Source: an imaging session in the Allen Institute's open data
# Ten somatostatin cells that wait for a picture, and a neighbour that waits for it to end

For an hour, a mouse watched flashing photographs to earn water, and the somatostatin interneurons in one patch of its visual cortex responded modestly. The screen then went gray, and two minutes later the mouse began to run hard. The cells stayed quiet. Then a film started, with no reward attached, and within a second they were far above their usual level in the task.

Ten of the twelve recorded cells followed this pattern. They needed something to look at, and the animal's state set how strongly they answered it. One neighbour did nearly the opposite. It burst freely on a blank screen, was shut off by each flashed image, and fired in the gaps between images and in the one stretch of film where the others fell silent.

## The cells and the experiment

Somatostatin (Sst) cells are inhibitory neurons that mainly target the dendrites of pyramidal cells, the excitatory neurons of the cortex. Other work shows that they are excited by local pyramidal cells and prefer large, high-contrast stimuli (Adesnik et al., 2012; Millman et al., 2020). Their excitatory synapses strengthen during a train of spikes, so their inhibition arrives with a delay (Stachniak et al., 2023). They inhibit, and are inhibited by, VIP interneurons, a class closely tied to movement and arousal.

This Allen Institute session followed twelve cells labelled through the Sst gene, 275 micrometres deep in primary visual cortex, around the lower part of layer 2/3. The mouse was a five-month-old male, head-fixed on a running disc. A calcium indicator, GCaMP6f, reported activity 31 times a second. Activity is given here as the percentage by which fluorescence exceeds a cell's resting level. On this scale noise alone reads about 2%, and sparse spikes may go unseen.

In the task, one of eight photographs appeared for a quarter of a second, followed by half a second of gray. It repeated until it was swapped for another, and a lick at the swap earned water. About 3% of flashes were omitted. This was the mouse's third session with these photographs, so they were no longer new but were not its training set. It caught 140 of 175 changes (80%), typically licking after 0.38 seconds. It was also impatient, licking on 8 of 25 sham changes and often ahead of time. Five minutes of gray screen came before and after the task, followed by ten repeats of a 30-second film.

The mouse ran for only 2% of the task, but for half of the final gray period and half of the film. That accident helps to separate seeing from running.

Ten cells responded clearly to the photographs and are called the image-driven cells below. The contrary neighbour is called the gap cell. The twelfth barely responded to photographs, answered mainly two brief moments of the film, and is left out of the averages. All measurements come from this one mouse.

## 1. The task uses a small part of the cells' range

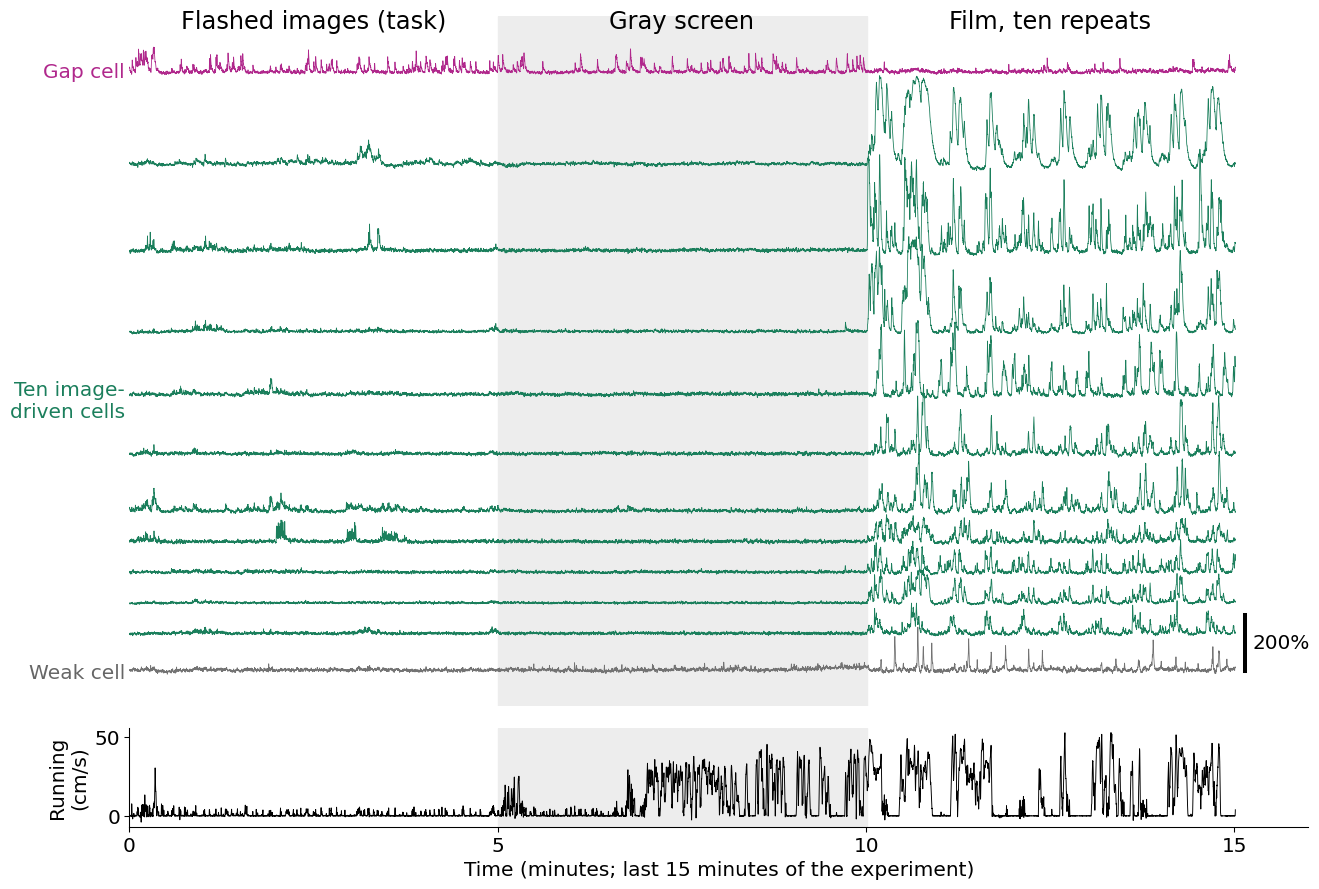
The figure shows every cell, on the same scale, through the last fifteen minutes. Its five minutes of task were the quietest of the hour, with flash responses a little over half their average size. The image-driven cells averaged 5% above rest during the whole task, 2% on the gray screen that followed, and 34% during the film. The median cell peaked at 18% for its best photograph and at 126% for its best film scene. Nine cells reached 6 to 15 times higher in the film. The tenth responded almost as well to its favourite photograph.

The film also recruited the cells together. At least five of the ten were more than 25% above rest for 35% of the film, for 0.1% of the task, and never on gray. Each cell followed the film reproducibly, with correlations of 0.51 to 0.86 between repeats. The population swelled at about 8, 11 and 16 seconds, and fell silent from about 24 to 28 seconds on every repeat.

Running explains some of the difference, but not all. With the mouse standing still, the film gave 15% and the task 4%. The pupil was wider during the film even then, but the difference remained at similar pupil sizes. A slow change in the recording cannot explain it. The mouse was already running when the film began, and the cells jumped from 2% to 32% within three quarters of a second.

One possible mechanism is that continuous, moving scenes keep many pyramidal cells firing for long enough to strengthen their synapses onto Sst cells. A quarter-second flash may end just as that process gets going. The indicator also accumulates during long responses and exaggerates high firing rates, so these ratios are not ratios of spikes. This session cannot say whether duration, motion, content or release from the task matters most.

## 2. Running amplifies visual responses but does little on a blank screen

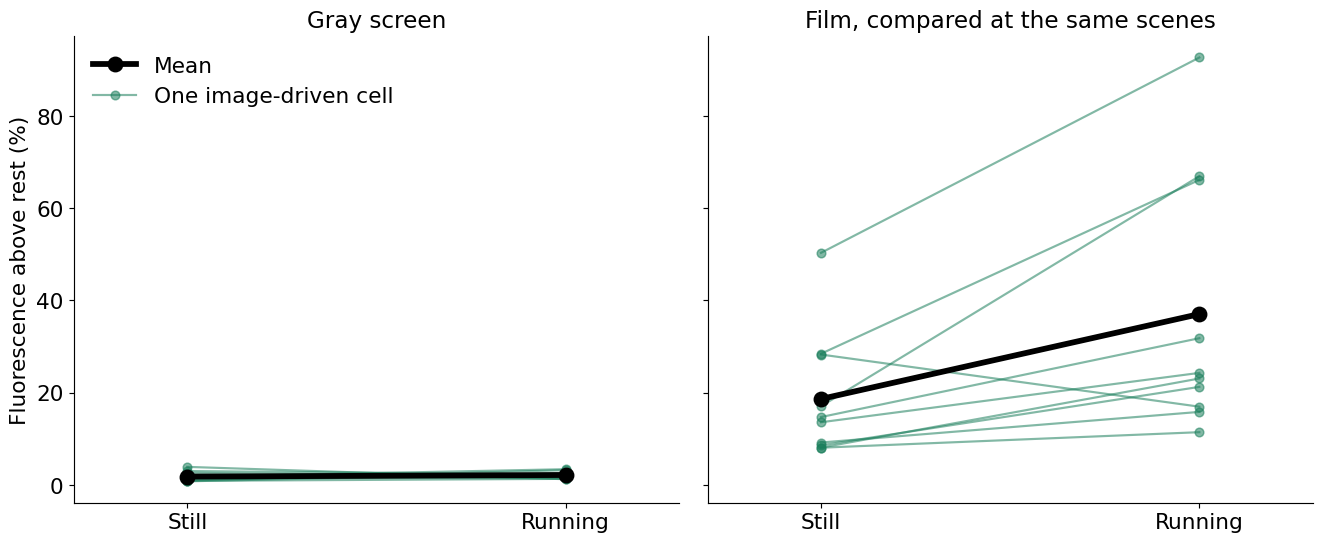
On the final gray screen, the mouse ran for about two and a half minutes at an average of 21 cm/s, with its pupil 23% wider than when it stood still. The image-driven cells scarcely changed, from 1.8% to 2.1%.

During the film, running doubled their activity, from 19% to 37%, comparing the same scenes on different repeats. Nine cells increased, by factors of 1.4 to 3.9. One fell to 0.6 of its still level, a reversal of borderline reliability. The first two repeats combined much running with unusually large responses. Without them the increase was 1.5-fold, still more than expected from mismatching running and repeats (p = 0.02). Small movements in the task had a similar effect: a flash raised fluorescence by 6.6 percentage points when the mouse was shifting on the disc and by 4.4 when it was still.

In the simplest account of locomotion, VIP cells switch on and silence Sst cells. That account fails here, as it has in other experiments with visual stimulation (Pakan et al., 2016; Dipoppa et al., 2018). The gray-screen result is less expected, because Dipoppa and colleagues found that running raised activity in most Sst cells even on gray. Probably running strengthens the visual responses of the cells' pyramidal inputs, or makes the Sst cells more excitable, and either effect shows clearly only once a picture supplies drive. Running and pupil size rose together during the film (correlation 0.75), so locomotion cannot be separated from arousal.

## 3. Without a picture, the cells show almost nothing

In ten minutes of gray screen, the ten cells together produced just four transients that rose more than 25% above rest, each as the mouse abruptly started to move. They need not have been entirely silent. In the film's lull all ten dimmed to 2 to 15% below their gray-screen brightness, so low, steady firing on gray remains possible.

Their small remaining fluctuations had an average correlation of only 0.05 between pairs. Cells with similar image preferences were no more likely to fluctuate together on gray. The pattern of correlations instead resembled the way cells brightened or dimmed as the tissue slowly drifted during the session (correlation about 0.5). The faint structure in this spontaneous signal may therefore partly reflect small movements through the plane of focus. It offers no evidence that the cells rehearse their visual responses.

The cells were equally indifferent to things that stopped. At the 157 omitted flashes, their fluorescence simply went on decaying. The next flash evoked 1.07 times the usual response, no reliable change. When the task ended, they were back at rest within about a second and a half, with no rebound. After thousands of flashes on a fixed beat, they showed no sign of keeping time. This fits cells that depend on strong pyramidal input and receive little of it from a blank screen.

## 4. Cells that rise together in the film prefer different photographs

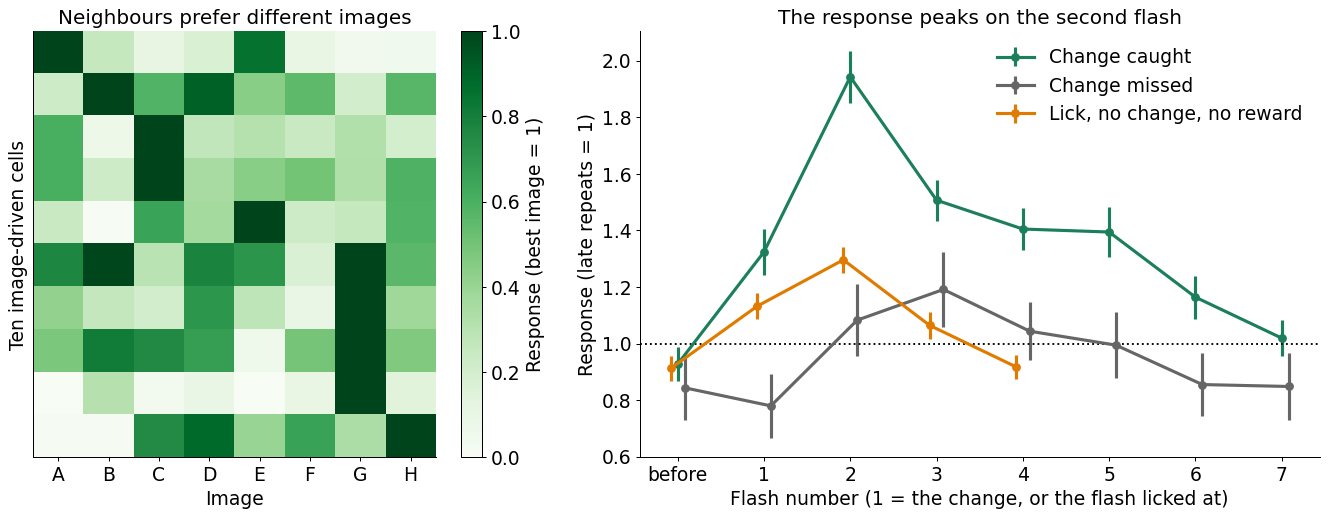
The left panel shows each cell's responses to the eight photographs. Responses reached half their height 90 to 210 milliseconds after image onset and peaked just after the image vanished. Most cells answered most images, but unevenly. In the median cell, the best image evoked 2.7 times the average response to the other seven. In the most selective cell the factor was ten.

Six different images were the favourite of at least one cell. The preferences of two cells were on average unrelated (correlation −0.03), whereas their average responses to the film were clearly alike (0.54). A single flash's responses in these ten cells identified the photograph 51% of the time on held-out trials, against a chance level of 12.5%. Running, pupil, eye and brain movements together did little better than chance. The preferences lasted, since patterns from one half of the hour identified images in the other half about 46% of the time.

Sst activity in this patch thus carries information about what is on the screen. Because preferences differ, the summed response is more even across images than that of a typical cell, varying by 25% of its mean against 68%. A plausible explanation is that each cell pools a different set of pyramidal cells, or a slightly different part of the visual field. A brief photograph would expose those differences, while a strong film scene would drive all the pools at once.

## 5. The largest response comes one flash after a detected change

A change detector should respond most to the first appearance of a new image. These cells responded most to the second, as the right panel above shows (bars are standard errors). On changes that the mouse caught, the first flash evoked 1.3 times the response to late repeats of the same image. The second evoked 1.9 times, and the third 1.5 times. The response returned to normal by the seventh flash, 4.5 seconds after the change. The first value is the least secure, because the lick jolts the brain at that moment, and it falls to 1.1 when the glow from surrounding tissue is fully subtracted.

The second-flash effect survived that subtraction and appeared in both halves of the session. All ten cells were enhanced, though the step up from the first flash came mostly from four. The enhancement was mainly a multiplication. Across cells and images, responses were scaled by 1.95 with little added constant, so each cell largely kept its preferences. On the nine occasions when the second flash was omitted, no response appeared.

The enhancement followed the mouse's behaviour more closely than it followed the screen. On the 35 missed changes, the first two flashes gave only 0.8 and 1.1 times the usual response. Misses were concentrated on three images, but the second-flash difference held within images (p < 0.001). When the mouse licked at an unchanged image and received nothing, the next flash gave 1.3 times the usual response.

Part of this is the effect of movement already described. The mouse was shifting on the disc during 98% of second flashes after a caught change, against 21% of late repeats, and late repeats with similar movement gave about 1.4 times the usual response. Measured running, pupil, licking and brain movement together accounted for nearly half of the second-flash enhancement.

The peak arrives about 0.6 seconds after the typical lick, too late to contribute to the decision. It probably reflects the movement and arousal that accompany acting and being rewarded, and that raise visual gain for a few seconds. Reward, vigorous licking and noticing the change cannot be told apart here. One guess is that the extra inhibition restrains pyramidal dendrites while the cortex is briefly more excitable.

## 6. One cell is shut off by each image and fires when it ends

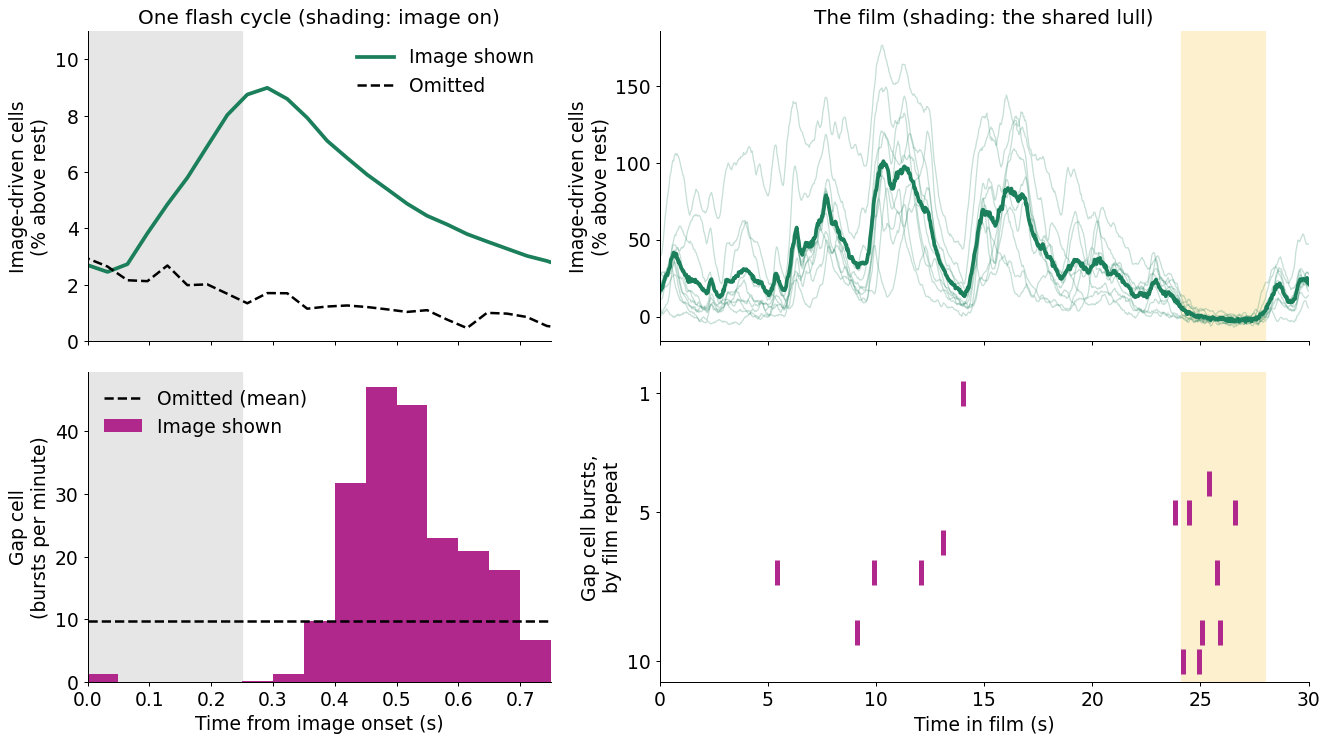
The gap cell produced sharp bursts, typically reaching about 50% above rest. It burst 14 times a minute on the first gray screen, 13 times a minute in the task and 9 times a minute on the second gray screen. The task hardly altered how often it fired, but dictated when, as the left panels show.

Between 0.10 and 0.35 seconds after image onset, the cell began only 6 bursts in 4,642 flashes. In the same window of just 157 omitted flashes it began 9, a rate more than forty times higher. The image itself therefore imposes the silence. Once the image had gone, the cell overshot. From 0.40 to 0.65 seconds it burst at 33 per minute, against 8 per minute at the same point after an omission, and a difference remained when the mouse did not lick. The chance of such a burst depended on which photograph had just vanished, ranging from 9% to 28%.

Behaviour strongly affected whether the cell used a gap. It burst after 47% of flashes that drew an unrewarded lick, 41% of rewarded changes, and only 7% of flashes with no licking nearby. Its bursts were followed about a second later by a 2 to 4% widening of the pupil. Yet the screen set their timing. Bursts after a lick came about 0.51 seconds after image onset whether the lick was early or late. And movement almost never overrode the image: in 972 flashes during which the mouse moved the disc, the cell began two bursts in the silent window. These timings also argue against an artefact of brain movement.

Not all movement was equal. On gray, the cell burst about 24 times a minute while the mouse shuffled, started or stopped, but only 6 to 7 times a minute during fast running or stillness. It seems to receive excitation linked to brief movements or surges of arousal, together with a stronger inhibition linked to vision. The overshoot could be a rebound from that inhibition, or excitation from cells that respond when an image disappears.

## 7. The film suppresses the gap cell, except where it silences the others

During the film, the gap cell's rate fell to 3 bursts a minute, although the mouse ran as much as on the preceding gray screen. Of its 15 bursts, 8 fell in the four-second lull shared by the image-driven cells, which makes up 13% of the film (right panels above). These came on five of the ten repeats. Within the lull it burst about 12 times a minute, much as on gray. Outside it, the rate was under 2. At the moments of its bursts, the other cells were on average at no more than about half their usual film level, an unlikely coincidence (p = 0.007), though one that rests on few events.

This profile resembles that of VIP cells, which are suppressed by high-contrast stimuli (Millman et al., 2020) and become active between flashes of familiar images (Garrett et al., 2020). The resemblance is incomplete, because VIP cells ramp up through an omission and are strongly driven by running, and this cell showed neither trait. Its identity is unknown. It could be an unusual Sst subtype or a cell of another class. This mouse line labels some fast-spiking interneurons, although only 2 to 3% of labelled cells in the upper layers of visual cortex (Hu et al., 2013). The cell was also very dim at rest and may have lain partly out of focus.

It is tempting to suppose that the ten image-driven cells inhibit it directly. The timing fits, but two observations argue against a simple seesaw. Photographs that drove the ten most strongly were not reliably followed by fewer or more bursts. And licking was accompanied by more activity on both sides. Any inhibitory population that follows the picture could produce the silence.

## What this patch of cortex suggests

Most Sst cells here behave like visually driven feedback inhibition with an adjustable gain. The picture decides which cells respond, the film recruits them together, and their response can roughly double during running or after a successful lick. Neither sustained running on a blank screen nor a missing flash visibly activates them.

Learning may contribute to the modest task responses. Sst activity is known to grow as a stimulus becomes familiar (Hayden et al., 2021), and these photographs were only in their third session. One session cannot test that idea. The focus also drifted, with resting brightness changing by factors of 0.6 to 2.3 over the task, so slow trends are not interpreted here. No pyramidal or VIP cells were identified in the recording, and the proposed connections remain inferences. The session does show that a cell with nearly opposite timing can sit among typical Sst cells under the same genetic label, and that an average over the twelve would have hidden it.

